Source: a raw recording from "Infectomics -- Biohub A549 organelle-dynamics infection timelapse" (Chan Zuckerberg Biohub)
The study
Live human A549 lung adenocarcinoma cells carrying fluorescent reporters are imaged in 3D over time on Mantis, a combined label-free and light-sheet microscope, to follow organelles with and without flavivirus infection. With this marker there are 16 Zika fields (well B3) and 4 uninfected fields (well A3). Fields of one well may overlap, so they are not independent replicates.

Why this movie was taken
It is one field of well B3, Zika virus at MOI 5. Left: fluorescence projection, green = TOMM20 (mitochondria), magenta = pAL17 (viral infection reporter). The archive labels the well G3BP1; TOMM20 is inferred from the plate name and signal pattern. From general knowledge, not the record, such reporters are anchored in the endoplasmic reticulum and enter the nucleus once cut by viral protease. Right: label-free phase of the same field, one plane. 67 frames, 30 min apart, 3 to 36 h after infection (start time taken from the archive); 0.227 µm per pixel. The projection may not span the full cell depth; gamma 0.7, fixed contrast, bright parts can saturate; no correction for bleaching, drift or focus. The field was not chosen for its content.

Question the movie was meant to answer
Do reporter location, mitochondria and cell shape change over this period, and if so, when and in which cells?

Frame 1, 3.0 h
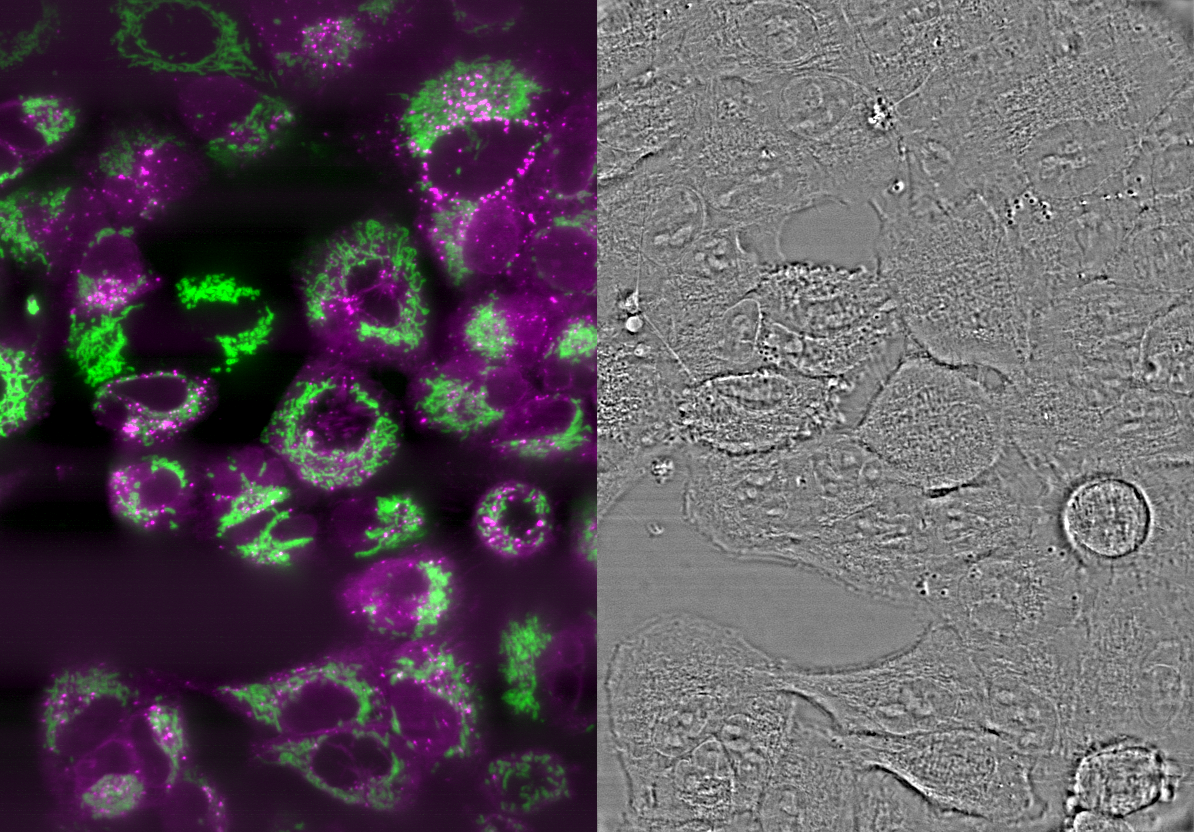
These are A549 lung epithelial cells in a nearly confluent sheet, spread flat against their neighbours around a few cell-free gaps. TOMM20, in the outer mitochondrial membrane, marks a network that normally keeps remodelling by fusion, fission and transport along microtubules. Zika virus translates its polyprotein on the ER, where its NS2B-NS3 protease helps cut it into working parts. If pAL17 works like similar reporters, the same protease would release it from the ER into the nucleus, so the movie asks when each cell makes that switch and what its mitochondria and shape do around it.

At 3 h, little viral protein is expected, and most cells fit an uncut reporter: pAL17 is hazy and punctate in the cytoplasm, and many nuclei stand out as dark ovals. A few nuclear regions carry a diffuse haze, which may be baseline signal or cytoplasm projected over the nucleus. The bright puncta are probably reporter aggregates or lysosomes. Expression varies: one cell beside the upper gap has almost no pAL17, so it cannot report infection. Mitochondria are mostly tubular and perinuclear, but that cell's are short and clumped, and it and a neighbour look granular in phase. Two cells are already round, one smooth and one rough in the lower corner, each either dividing or detaching. Such early differences cannot yet be credited to virus.

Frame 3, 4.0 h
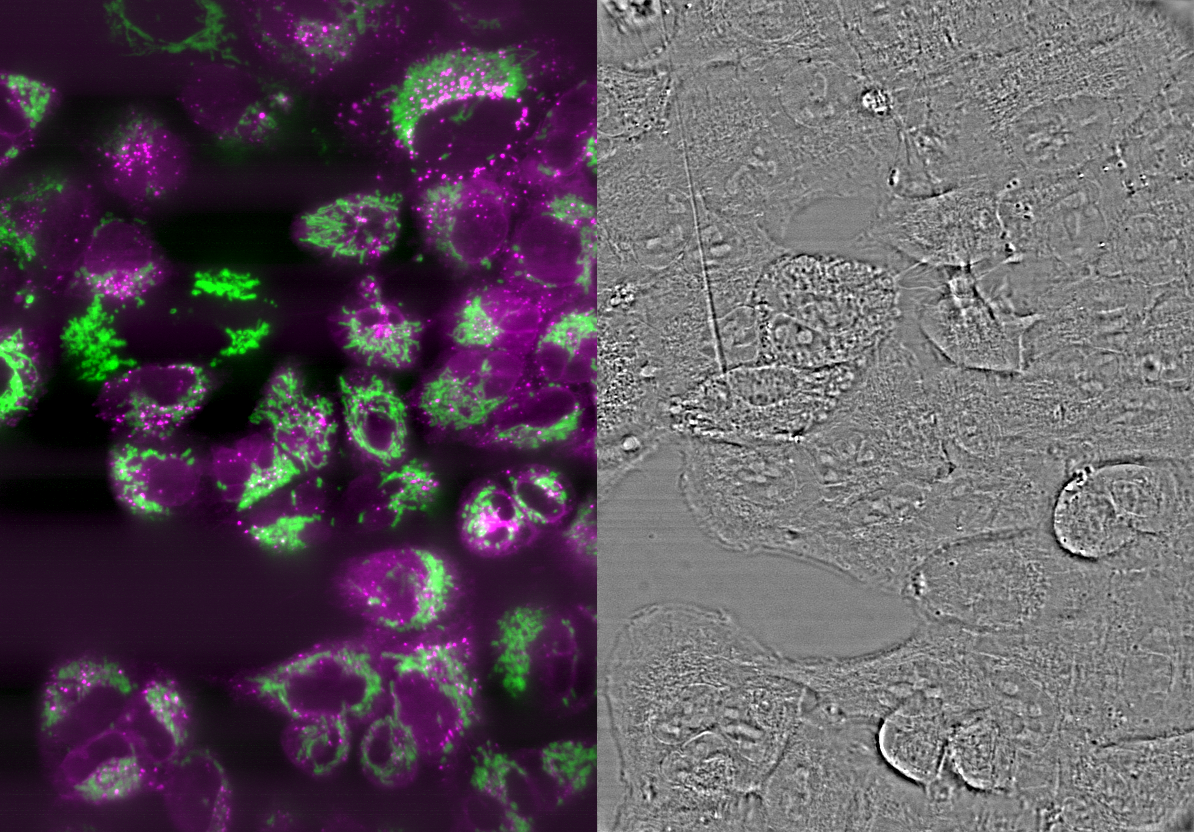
At least four cells complete division within this hour, so the sheet is still cycling rather than showing infection-driven rounding. The smooth round cell noted earlier was mitotic: it is a pair by 3.5 h. Two large neighbours beside the central gap and a cell near the lower edge pull in, the central ones leaving retraction fibres attached, and each is replaced by two cells at 4 h; the rough one in the lower corner flattens and may have divided too. Mitotic rounding comes from cortical actomyosin tension and weakened substrate adhesion, which the daughters reverse as they respread. Mitochondria surround the central region, then are shared between daughters, still largely tubular.

pAL17 stays mainly cytoplasmic and punctate, with no clear nuclear switch. Brightness in the compact daughters probably reflects their thickness, and reporter may mix during nuclear-envelope breakdown, so new nuclei need caution.

The granular, reporter-poor cell holds its area: one of its mitochondrial patches shrinks, but the others do not and the cell does not contract. Its granular look and clumped mitochondria could mean stress, but the cause is unknown.

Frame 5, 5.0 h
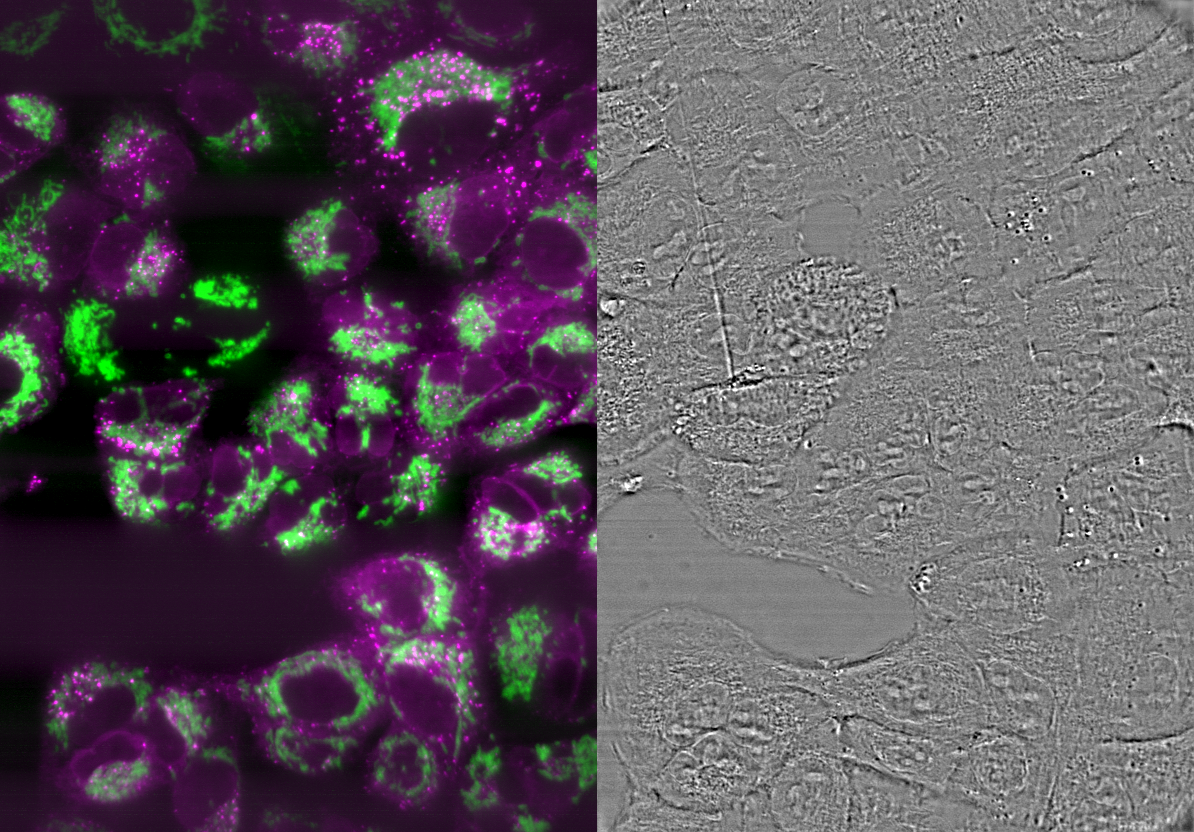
The daughters of the recent divisions are respreading and rebuilding interphase organization, so the last hour's rounding was reversible mitosis rather than infection damage. The sharp-edged, compact pairs flatten largely by 4.5 h and merge into the sheet by 5 h. Renewed adhesion and protrusion probably drive this, and spreading cells narrow the upper gap. As microtubule arrays recover after division, several small central cells gather TOMM20-labelled mitochondria to one side of the nucleus.

That move uncovers a faint, even pAL17 haze over some nuclei. It could be reporter trapped during mitosis or out-of-focus cytoplasm, and it stays weaker than the puncta, so it is not convincing cleavage. Other nuclei remain dark, and pAL17 rims around a few fit reporter still held in the ER and nuclear envelope.

The granular, reporter-poor cell keeps its clumped mitochondria, with some short fragments apart from the clumps, but neither rounds up nor lyses: its stress looks sustained, not yet terminal.

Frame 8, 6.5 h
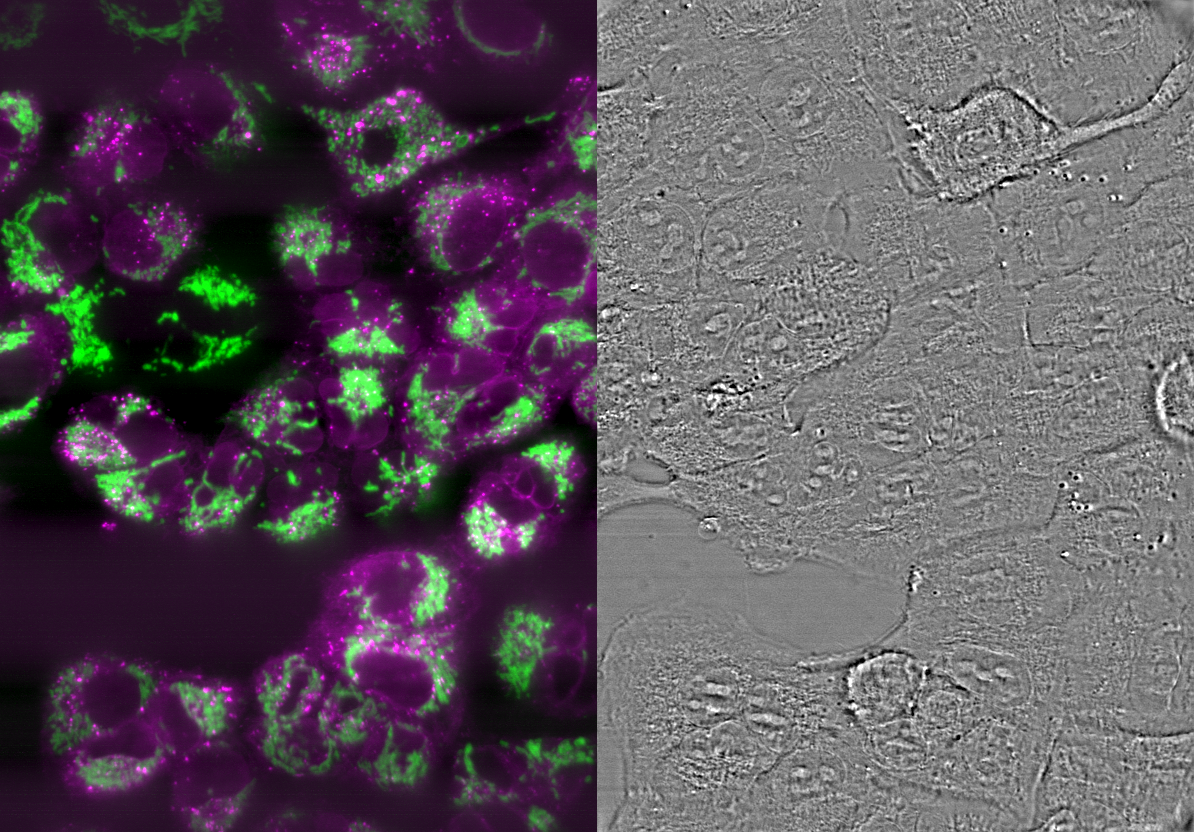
The sheet is still behaving as a cycling, motile epithelium, with no convincing sign that viral protease has released pAL17. The flat cell below the central gap pulls in at 5.5 h and is round by 6.0 h. By 6.5 h its mitochondria surround more than one dark compartment beside a smaller round body, so it has probably divided. A cell at the right margin stays round from 5.5 h, but too little of it is visible to tell mitosis from stress.

The large upper cell redistributes its mitochondria from one side to all around the nucleus, then contracts abruptly after 6.0 h, leaving a long process attached. Its nucleus is still visible, so this may be premitotic rounding, retraction or early injury. pAL17 stays punctate and excluded from its nucleus.

Neighbours advance into the gaps. The reporter-poor cell looks smoother in phase and its mitochondrial clumps loosen slightly, weakening my earlier reading of sustained stress.

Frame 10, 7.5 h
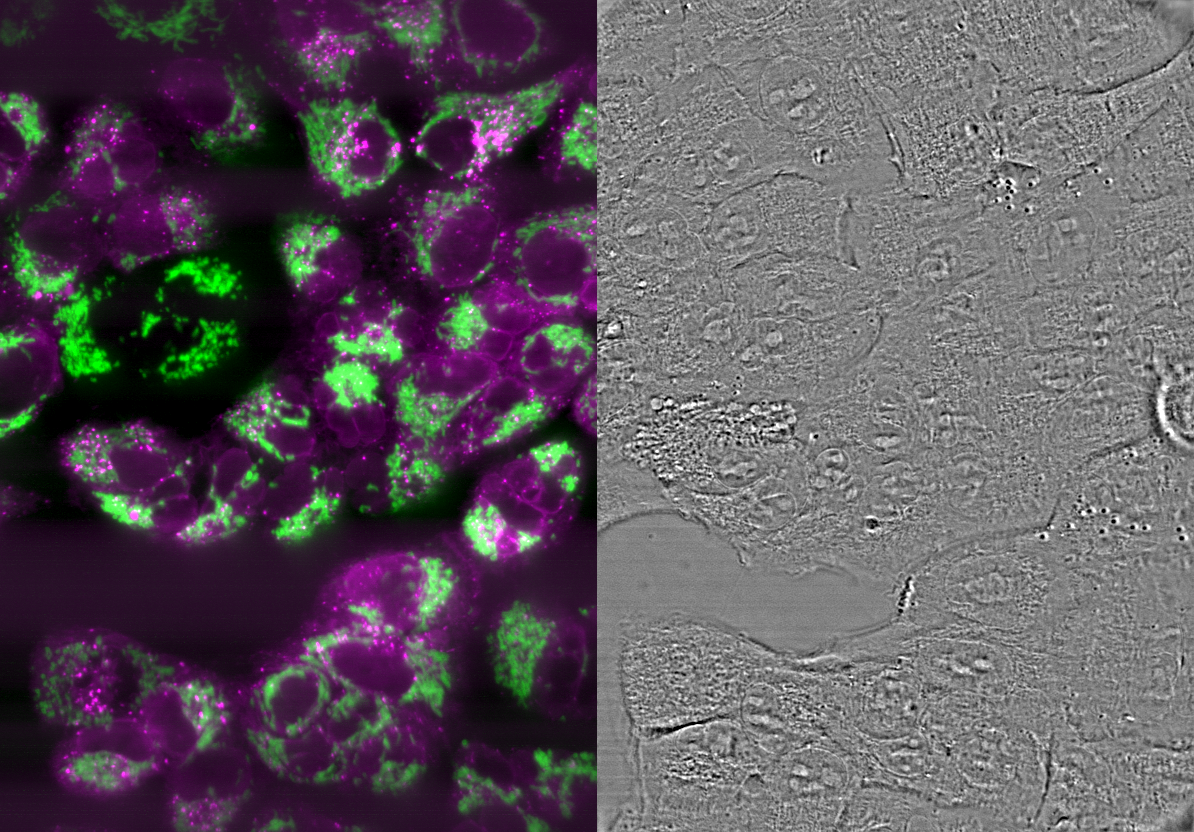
The sheet is still cycling, and the large upper cell resolves my earlier doubt: its contraction was mitosis, not injury. Within half an hour of rounding it has become two flat cells, each with a mitochondria-lined nucleus by 7.5 h. Their pAL17 puncta gather close to or over the nuclei, probably vesicles or aggregates collected near the centrosome after division. The signal stays in discrete spots rather than filling the nucleus, so it does not suggest protease release.

The cell rounded below the central gap also respreads by 7.0 h, consistent with division. In the lower-left cluster, another cell pulls its edge inward and its mitochondria and puncta come to occupy its centre, where a dark nucleus was clear earlier; it may be preparing to divide.

The right-margin cell stays round after two hours, making ordinary mitosis less likely. A coarse granular patch appears above the central gap by 7.0 h, perhaps ruffling or vacuoles where cells overlap. The reporter-poor cell keeps clumped, fragmented mitochondria but remains spread.

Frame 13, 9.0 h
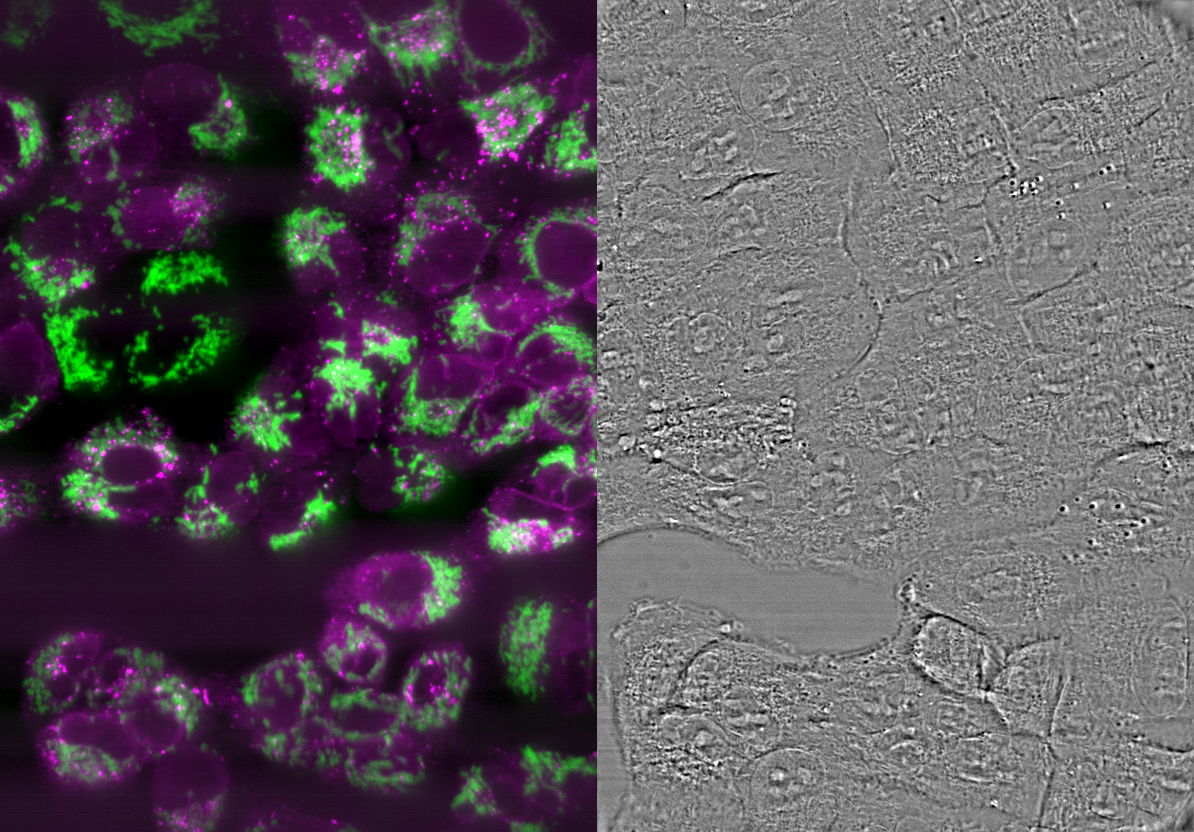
The sheet keeps cycling, and two more cells complete division. The lower-left cell I suspected was premitotic rounds up by 8.0 h. At 8.5 h it is a blebbing pair, and by 9.0 h the daughters have largely flattened. Such blebs are common in cytokinesis, when cortical tension lifts membrane off weak cortex; their rapid loss argues against apoptosis. The flat cell below the central gap follows, round at 8.5 h and two cells by 9.0 h, each with mitochondria around its own nucleus.

The upper daughters now gather mitochondria and pAL17 puncta to one side of the nucleus, as the earlier daughters did, probably as microtubules reorganize around the centrosome. pAL17 remains darker in most nuclei than in cytoplasm, including the bright cell at the gap, so protease release is still not evident.

The right-margin cell roughens at 8.5 h and is no longer round at 9.0 h. Respreading after slow mitosis is possible, but so is detachment. The granular patch partly subsides, and the reporter-poor cell stays spread with fragmented mitochondria.

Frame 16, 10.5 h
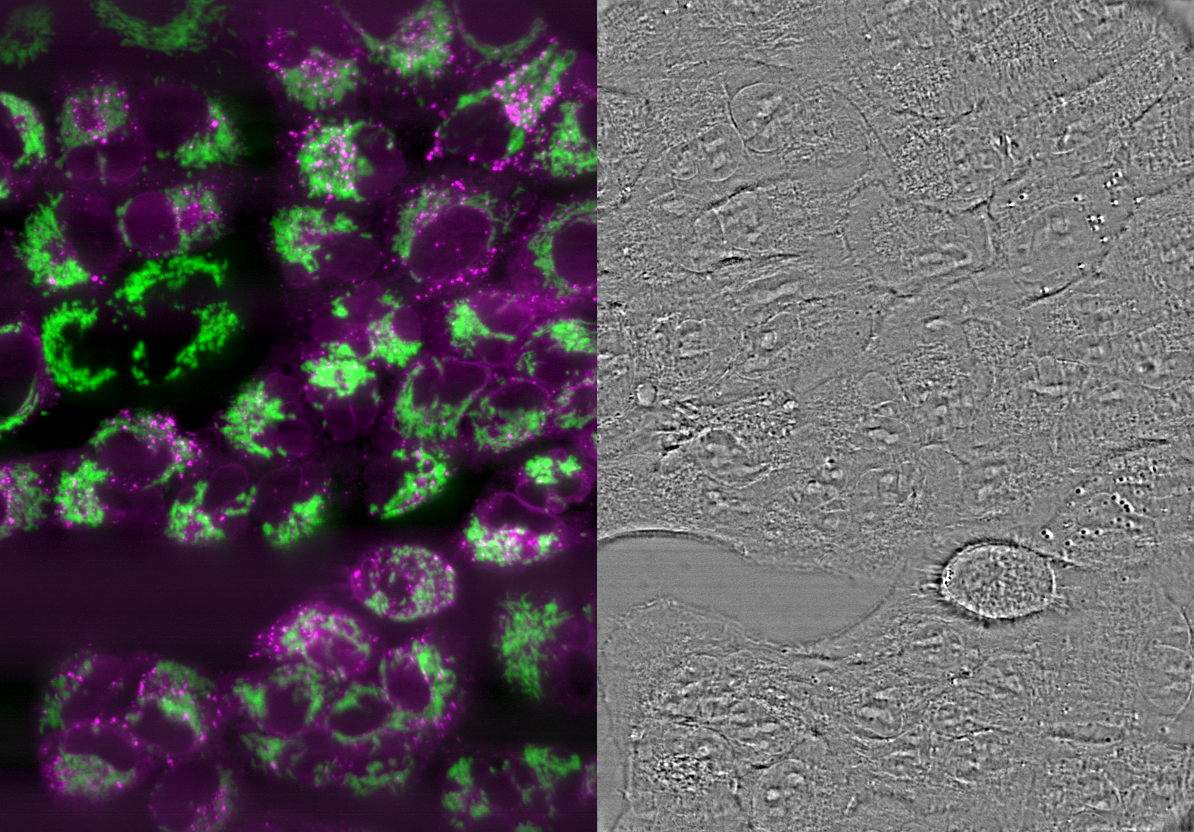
The sheet is still cycling: the pAL17-bright cell at the tip of the lower gap has probably entered mitosis. It stays flat through 10.0 h, its mitochondria beside a dark oval nucleus. By 10.5 h it is round, held by retraction fibres, with mitochondria throughout and no clear nuclear outline. Onset within one frame and loss of that outline favour mitosis over injury; division has not yet been seen. If the envelope has broken down, reporter can mix now, so this cell's pAL17 says little about protease.

Just below, the compact daughter flattens by 9.5 h; its puncta first gather near the nucleus, then disperse as mitochondria spread.

Small central nuclei carry thin pAL17 rims and lines, probably nuclear-envelope folds or borders between overlapping nuclei. That fits reporter still held in ER and envelope; their faint haze has not clearly brightened.

The reporter-poor mitochondria now form smoother arcs around at least two dark, nucleus-sized areas, so what I called one stressed cell may be two or more, or a binucleate cell.

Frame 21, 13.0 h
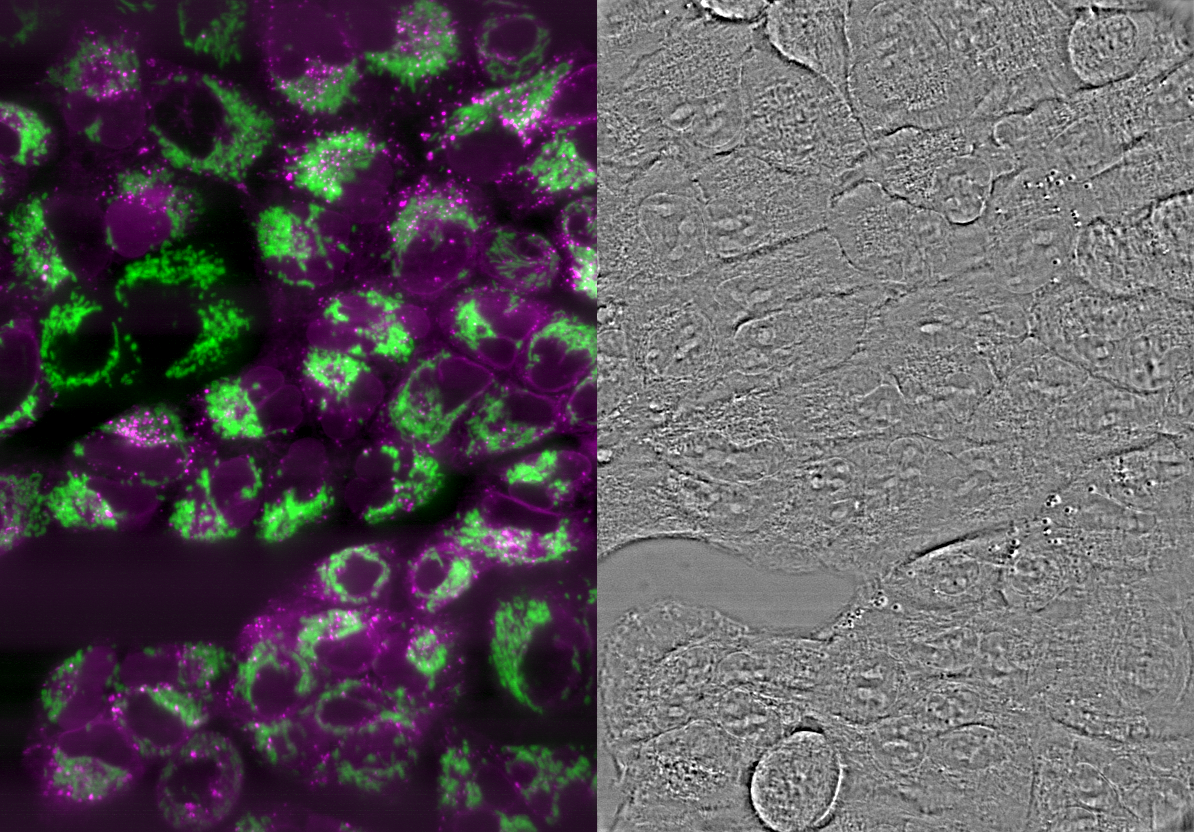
One cell now gives the first convincing sign of viral protease activity. In the flat cell just above the reporter-poor group, pAL17 first gathers in a diffuse patch beside the nucleus, already visible at 10.5 h, then fills the nucleus evenly, rising from about 11.5 h until it clearly exceeds neighbouring nuclei by 13.0 h. The cell does not round or divide, so mitotic mixing is unlikely; NS2B-NS3 has probably cut the ER anchor. The patch may be ER remodelled around viral replication sites, though Golgi is possible. Its mitochondria still hug that side as a fine network, so the switch precedes any obvious mitochondrial or shape damage.

Elsewhere the sheet keeps dividing. The pAL17-bright cell at the gap, round until 11.5 h, is two cells at 12.0 h and flattening by 13.0 h; its daughters' nuclei stay dark, showing that mitosis alone need not load nuclei with reporter. Cells at the upper edge and right margin also round at 12.0 h and respread, at least one as a pair. A lower-edge cell has just rounded.

